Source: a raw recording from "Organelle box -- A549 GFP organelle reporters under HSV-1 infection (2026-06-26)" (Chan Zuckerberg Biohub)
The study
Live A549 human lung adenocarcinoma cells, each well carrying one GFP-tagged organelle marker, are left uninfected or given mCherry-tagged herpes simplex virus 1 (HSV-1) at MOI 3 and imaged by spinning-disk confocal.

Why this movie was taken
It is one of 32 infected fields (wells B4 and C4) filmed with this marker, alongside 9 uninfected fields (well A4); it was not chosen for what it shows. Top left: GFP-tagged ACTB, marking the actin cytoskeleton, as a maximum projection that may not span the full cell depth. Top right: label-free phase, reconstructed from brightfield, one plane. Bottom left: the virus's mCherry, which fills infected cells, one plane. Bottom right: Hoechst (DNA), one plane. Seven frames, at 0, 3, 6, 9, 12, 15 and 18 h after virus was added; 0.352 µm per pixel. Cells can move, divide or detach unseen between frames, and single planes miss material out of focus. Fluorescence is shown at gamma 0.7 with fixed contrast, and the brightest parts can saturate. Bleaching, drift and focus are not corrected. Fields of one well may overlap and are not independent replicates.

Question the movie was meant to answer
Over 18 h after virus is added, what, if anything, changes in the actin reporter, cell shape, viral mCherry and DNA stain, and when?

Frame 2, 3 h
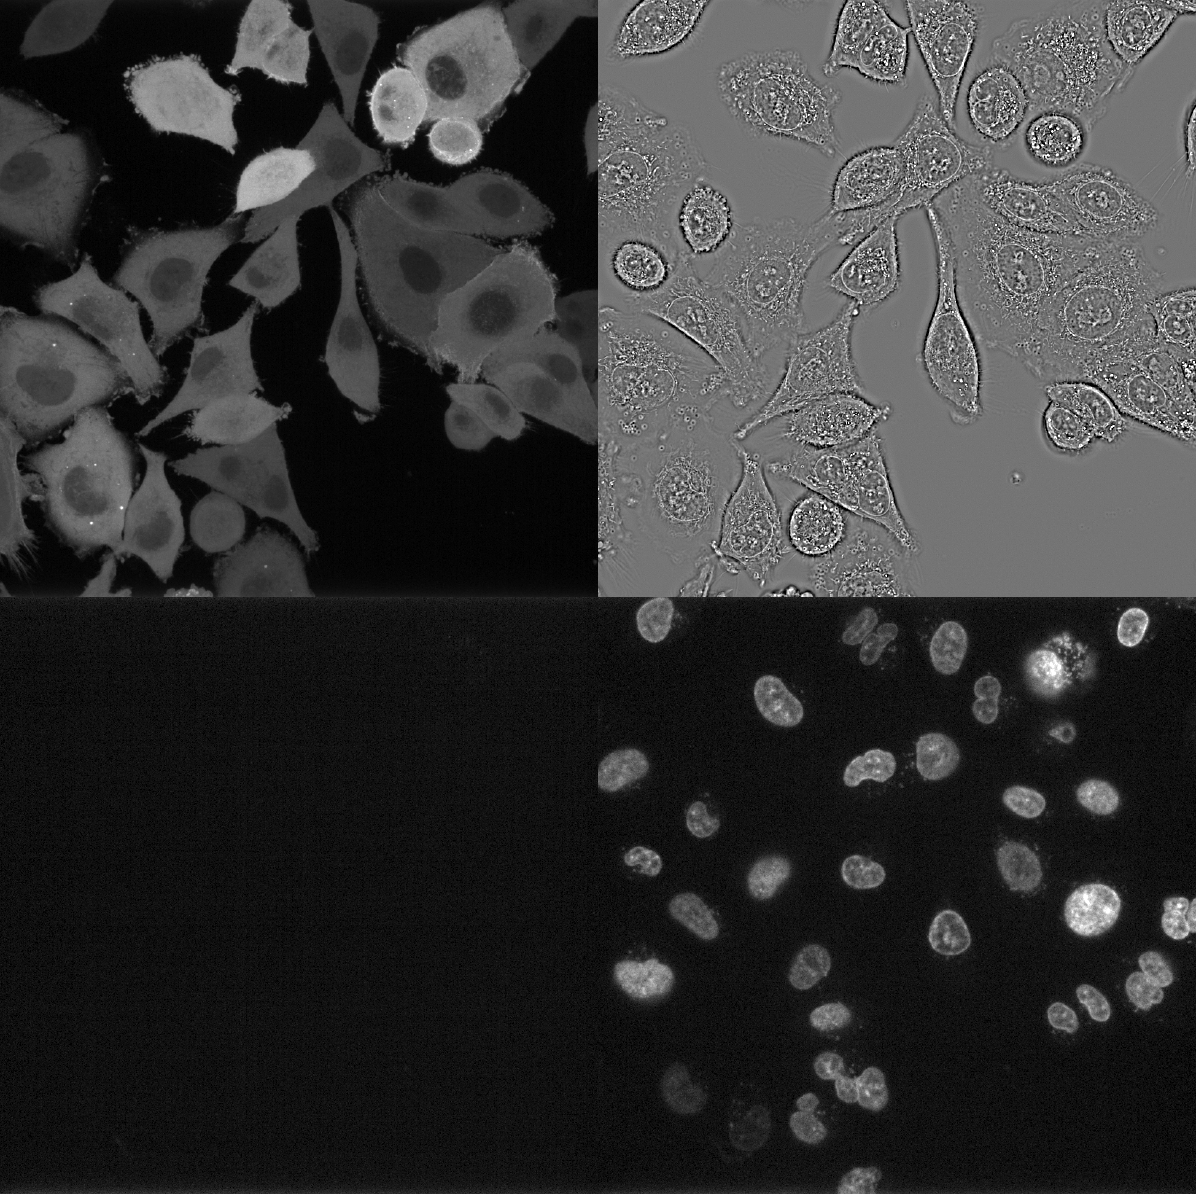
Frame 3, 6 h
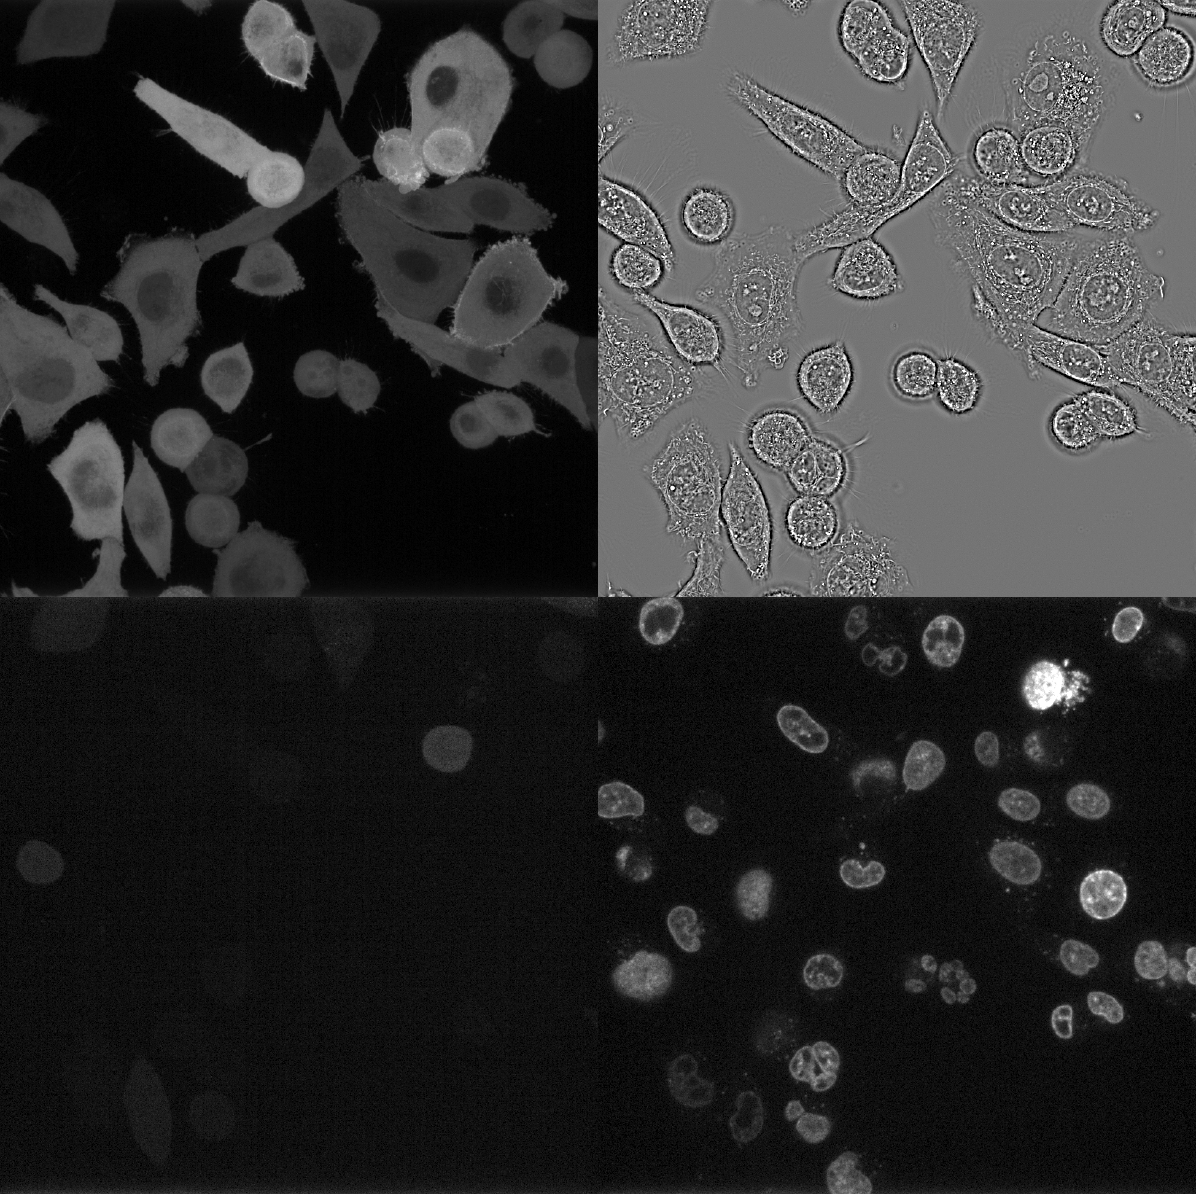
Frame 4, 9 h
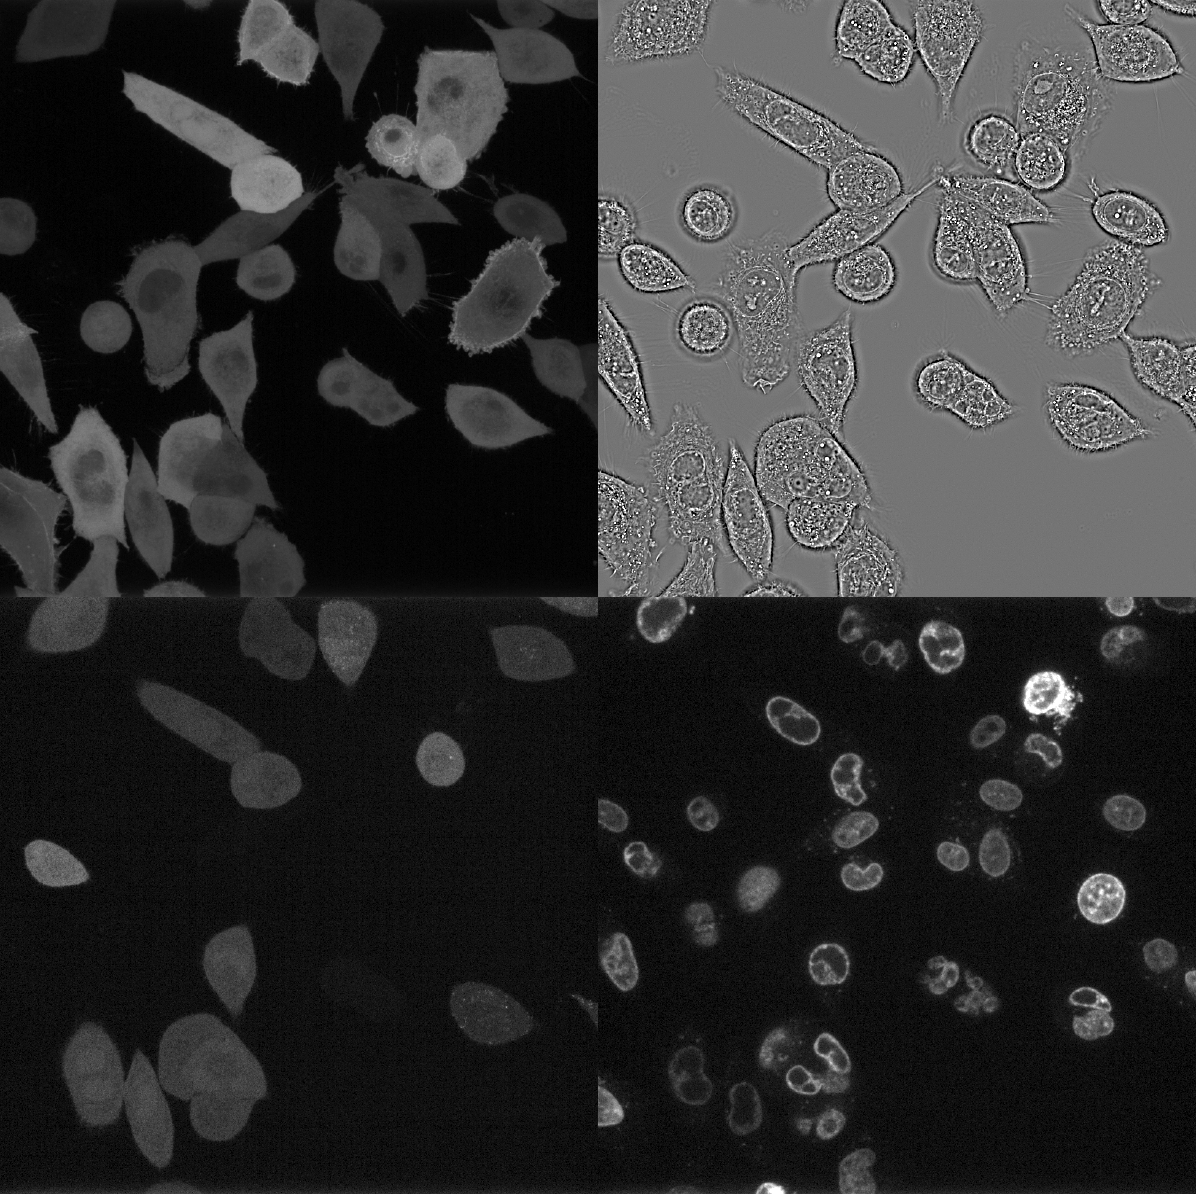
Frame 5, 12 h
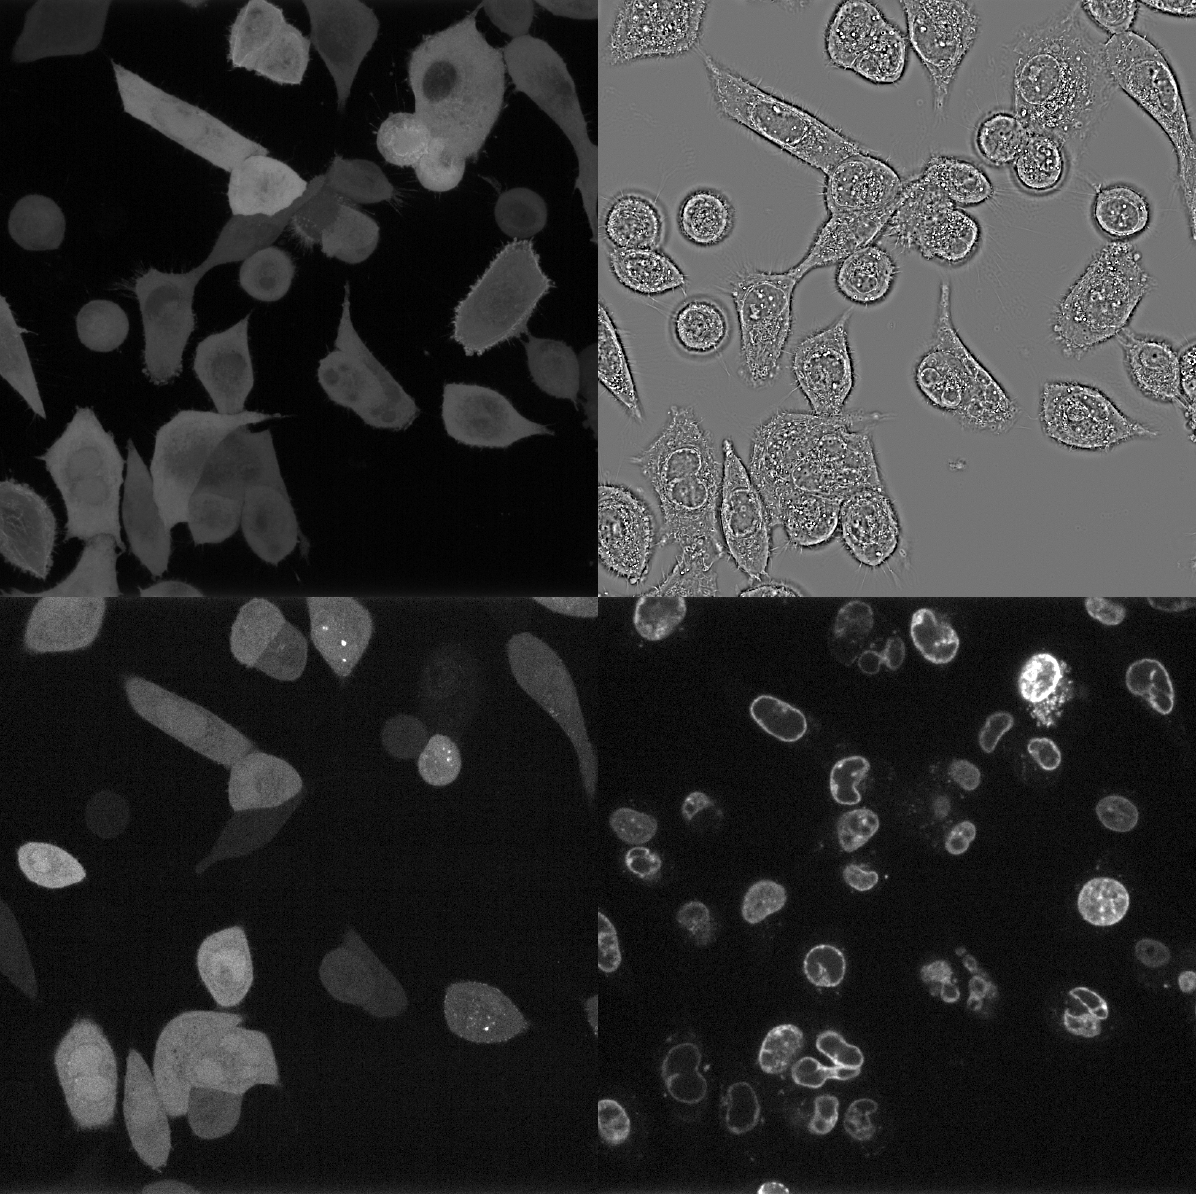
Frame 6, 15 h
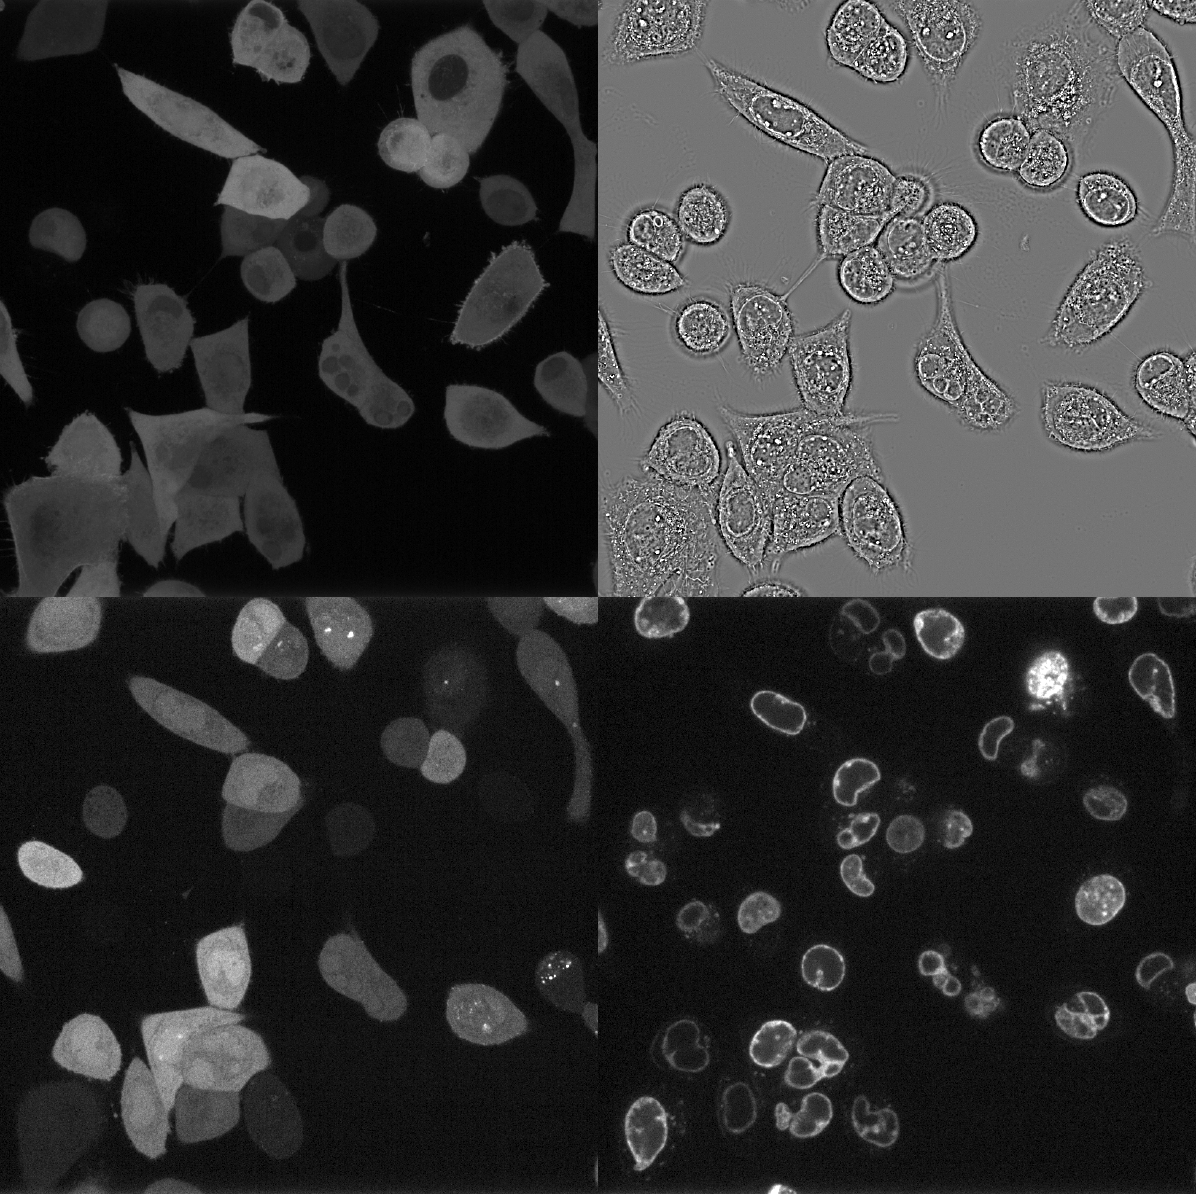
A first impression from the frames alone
A cell with shattered nuclei enters viral expression, and its many small nuclear bodies seem to swell into a packed, foam-like set that excludes ACTB-GFP. Seen: one spindle with one nucleus at 3 h is replaced by 6 h by two touching round bodies, each with several small nuclear bodies. From 12 to 18 h the bodies that exclude ACTB-GFP look larger and more tightly packed, with only thin septa of actin-containing cytoplasm between them. mCherry rises from a trace at 9 h, and Hoechst is rim-like in some bodies. Established: ICP0 is reported to disrupt centromeres and cause division without segregation, and HSV-1 replication compartments can enlarge nuclei. Inference: a failed mitosis during early infection produced micronuclei, and several of them then supported viral replication. This would be a natural test of whether one incoming genome pool can serve many separate nuclei. Alternatives are ordinary mitotic error, or cytoplasmic vacuoles mixed among the nuclei.

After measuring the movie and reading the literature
A cell with shattered nuclei becomes infected
In one of three herpes-infected fields, a cell with one nucleus was replaced within three hours by two touching cells with many small nuclei, which then made viral protein; only one small nucleus clearly grew and hollowed, and a similar cell in another field was already broken up when virus was added.

One event in one of three infected fields is real. At 0 and 3 h a single cell with one nucleus sits at the edge of open substrate; at 6 h two round bodies touch there, each holding several small Hoechst bodies. The likely reading is a division that missegregated its chromosomes in the unfilmed interval. The pair flattens and survives to 18 h. Viral mCherry appears in both halves at 9 h and rises roughly in step, which argues against apoptosis.

What counts against the first reader comes next. The swelling of the set is mostly not growth. GFP-excluding area rises about fivefold, but the Hoechst footprint is unchanged from 6 to 15 h while the cell spreads; in a maximum projection a hole is visible only where the cell is thin, so flattening could produce the trend. Hollow Hoechst rims do not follow infection in this cell: five of five measured bodies are hollow at 6 h, before mCherry, and three of five at 18 h. In the right daughter only one of ten GFP holes matches a Hoechst centroid, at chance, so vacuoles are not excluded there.

What survives is narrower. In the left daughter three of five holes at 15 h and three of four at 18 h match Hoechst bodies, against a chance of 0.12-0.18 per hole. Those bodies exclude actin-GFP and hold slightly more mCherry than cytoplasm, though three of seven measurements are within the upper range of random positions. One body appears to enlarge, about 4 to 7.7 um, and ends deeply hollow; a second ring does not grow. A plane change or fusion could contribute.

Other movies weaken a viral cause. In B4_12 a doublet with small nuclei already exists at 0 h; its later cell becomes strongly mCherry-positive with three larger, deeply hollow bodies. None was seen by eye in C4_13 or in three uninfected fields, but these counts cannot give a rate, and the automated small-object fraction differed even at 0 h.

Across the three infected fields the core-to-rim ratio falls from about 2 to 0.7-1.0, against 1.9-3.2 in controls. Margination and late nuclear enlargement are established, and so is division without segregation after ICP0 expression. Left as new is only that two micronucleated cases, one predating the virus, went on to express viral protein. Whether each small nucleus replicates virus, which would bear on how few incoming genomes are shared out, is untested: it needs a replication marker, a lamin marker and minute-scale filming.

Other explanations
1. ICP0-driven centromere loss caused the failed mitosis (about 0.2). For: timing; reported effect. Against: same morphology at 0 h in B4_12. Untested.
2. Some holes are vacuoles (possible for a few, about 0.3; for most, 0.1). For: holes (342,343) at 18 h and (335,347), (348,362) at 15 h have no distinct Hoechst partner; right daughter matches 1/10, at chance. Against: the matched left bodies hold mCherry and Hoechst.
3. Apparent swelling is flattening seen in a maximum projection (main contributor, about 0.8). For: Hoechst footprint flat 6-15 h against 4.6-fold more hole area. Against: one ring grows in single-plane Hoechst, though a plane change could mimic that too.
4. Small nuclei fuse (about 0.25). Fewer, larger rings late in the left daughter and in B4_12; not tracked.
5. Apoptotic fragmentation (about 0.05). Against: respreading and rising mCherry.
6. Replacement by an unrelated pair between 3 and 6 h (about 0.1). Not excluded at 3 h sampling.

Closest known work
Nearest opened: PMC3447814 (keyword passages). It states that cells expressing ICP0 before mitosis stall and eventually divide prematurely without segregation, giving aneuploidy, citing Lomonte and Everett 1999. Same: a bad division early in HSV-1 infection. Differs: the passages do not follow the daughters into late infection; here causation is not shown. What is left as new is only the single-cell follow-up: micronucleated daughters go on to express viral protein (1 main event, plus 1 cell in B4_12).
PMC112980 (Lomonte and Everett 1999): tried, not openly available.
PMC6832731 (passages): HSV-1 marginates chromatin; Vero nuclear volume rises from 580-600 um3 at 4-8 h to about 1000 um3 at 12-16 h. Same: rims and enlargement. Differs: no micronuclei in the passages.
PMC6546242 (passages): each incoming genome can form its own replication compartment, usually single-digit numbers per cell. Differs: compartments within a nucleus.
PMC5378911 (abstract only) and PMC5138200 (abstract only): margination; limited genomes expressed.
No paper on HSV replication in separate micronuclei surfaced; title/abstract searches of open papers only.

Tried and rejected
GFP-hole area as nuclear swelling: rejected, confounded by flattening and projection. Hollowing over time as evidence of replication: came out against the claim (5/5 at 6 h, 3/5 at 18 h). Hole-to-Hoechst matching in the right daughter: at chance, 1/10. Integrated Hoechst as DNA mass: rejected, single plane; 61,664 at 6 h and 121,239 at 18 h. Automatic ring finder at face value: rejected, fits gaps and the parent nucleus interior. Small-object fraction as micronucleation rate: 0.11, 0.19, 0.09 infected against 0, 0.02, 0 uninfected at 18 h; 0, 0.06, 0.09 against 0, 0.04, 0 at 0 h, so a difference exists before infection, and rimmed or lobed nuclei are over-split. Population nuclear area shows no clear steady rise in infected fields, so general enlargement is not demonstrated here.

